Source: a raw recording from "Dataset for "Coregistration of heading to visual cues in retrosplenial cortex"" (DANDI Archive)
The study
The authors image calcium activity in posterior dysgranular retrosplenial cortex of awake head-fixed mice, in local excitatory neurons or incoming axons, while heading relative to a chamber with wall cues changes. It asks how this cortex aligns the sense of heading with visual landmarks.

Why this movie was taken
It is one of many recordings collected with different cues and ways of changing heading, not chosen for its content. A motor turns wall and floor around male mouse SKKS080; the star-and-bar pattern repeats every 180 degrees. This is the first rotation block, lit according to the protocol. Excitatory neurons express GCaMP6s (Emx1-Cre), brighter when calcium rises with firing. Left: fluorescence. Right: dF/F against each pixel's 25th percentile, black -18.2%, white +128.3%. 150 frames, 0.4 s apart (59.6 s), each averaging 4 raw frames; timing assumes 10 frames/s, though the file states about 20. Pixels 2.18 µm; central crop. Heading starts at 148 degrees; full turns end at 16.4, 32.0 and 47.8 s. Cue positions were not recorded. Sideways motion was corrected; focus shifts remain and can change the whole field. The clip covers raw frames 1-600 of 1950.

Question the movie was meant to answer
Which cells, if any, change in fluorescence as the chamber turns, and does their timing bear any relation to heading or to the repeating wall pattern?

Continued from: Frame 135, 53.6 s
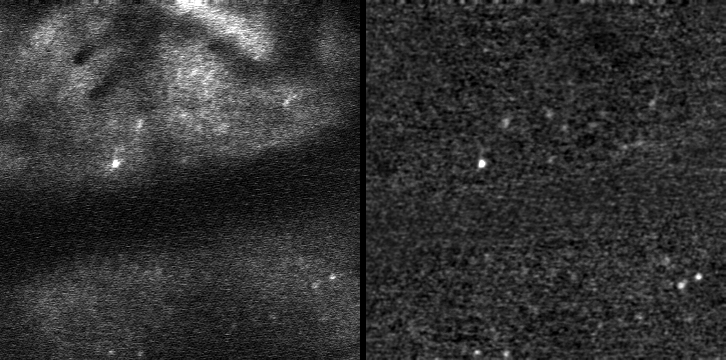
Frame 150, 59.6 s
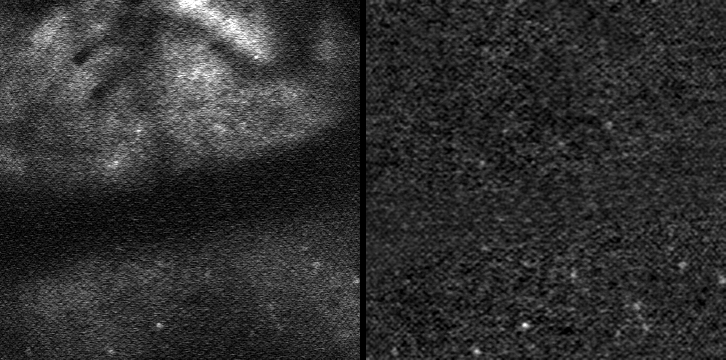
The excitatory neurons finish the clip still trading activity without settling into a clear half-turn or full-turn rhythm. The left-central cell beside the large vessel keeps about two thirds of its peak at 54.4 s and is near baseline by 55.6 s, a fall that fits calcium clearance after firing. It returns at 56.0 s, is intense with its short process at 56.8 s and fades from about 58 s. Two strong signals about 70 degrees apart argue against one narrow heading response.

Right of centre, the half-turn return predicted near 54.4 s does not appear. The same cell fires instead from 58.0 to 58.8 s, about 12 s after its last onset, near the opposite phase of the wall pattern. Earlier half-turn spacing was therefore not a fixed response to the pattern, unless defocus hid a burst. The right-hand vessel-side cell also flares again, at 56.8 s, far from the heading of its 33.2 and 49.2 s peaks.

Across the vessel, the bright pair fades as a neighbour rises by 54.8 s, holds for over two seconds and dims. A deep spot stays bright until 58.0 s, then declines. Over nearly four turns, individual cells show transients, but no cell's timing ties it reliably to heading or to the pattern.

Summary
Excitatory neurons of retrosplenial cortex receive visual and head-direction signals. Spikes let calcium in, GCaMP6s brightens, and clearance dims it over a second or more. With the head fixed, the turning chamber should act mainly through vision, although behavioural state can also drive firing.

Activity stayed sparse, passing between compact spots that are probably somata or dendrites. An upper central cell appeared active from 0.4 to about 5 s; a left-central cell dominated around 8 s, a vessel-side cell near 10 and 18.4 s, and a second upper central focus, about 12 µm from the first and perhaps a neighbour, from 28 to 33 s. Across the large dark band, probably a vessel, one cell dominated from 40.4 to 43 s. A right-of-centre cell fired strongly from 46.4 to 48 s and halved by 48.8 s. A left-central site beside the vessel flared at 53 and 56.8 s. By 59.6 s the brighter tissue was nearly quiet. The whole field brightened by nearly a fifth at the first step and wavered by several per cent later, so optical changes probably altered many signals.

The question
Partly. Individual cells change as the chamber turns: the upper central focus (28 to 34.4 s), the right-of-centre cell (from 45.6 s) and one across the vessel (40.4 to 44 s) rise and fade as calcium transients should.

No single cell is shown to follow heading or pattern here. The left vessel-side cell peaked near 2.8, 10, 18.4 and 28.8 s, but also at 4.4 and 13.6 s, then stayed mostly quiet. Its right-hand neighbour was active near one heading on all four turns (2.4, weakly 17.6, 33.2 and 49.2 s), yet also at 6.4, 52.4 and 56.8 s. The right-of-centre site brightened at 38.8 and 46.4 s, missed 54.4 s and fired at 58.4 s. Across about 80 sites, locking to a full or half turn was no commoner than expected by chance, and the field's overall brightness did not follow heading. A second recording of the same field and pattern gives a weak hint: heading profiles of 56 sites agreed slightly between recordings (mean correlation 0.16, above all shuffles), best near the same heading and without a second peak at 180 degrees. This is one exploratory comparison; repeats within this clip were inconsistent, so tuning is neither established nor excluded.

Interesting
1. Some sites stayed active for seconds: the opening upper central one for about 100 degrees of turning, and two deep spots across the vessel, one from 44 to 53 s with a lull and one from about 50 to 58 s. This could mean sustained firing related to arousal or broad heading tuning. I am moderately sure the signals are prolonged, but unsure why. Pupil and locomotion recordings, compared between rotation and a stationary chamber, would help.

2. Neighbouring spots sometimes took turns: one upper central site handed over to activity about 40 µm above it at 28.0 to 28.8 s and again at 45.6 s, although the upper focus differed by about 9 µm between the two. This might reflect local sequences. My confidence is low, because two examples could be chance or focus. Volumetric imaging over many turns, tested against shuffled timing, would decide.

3. Several spots brightened with a short process, as at 20.0 and 53.6 s, suggesting that calcium enters soma and dendrite together, as reported for layer 5 cells of visual cortex (PMC6974354), or that some spots are cross-sectioned dendrites. My confidence is moderate to low. Faster, higher-magnification imaging with a static red marker could separate these from plane movement.

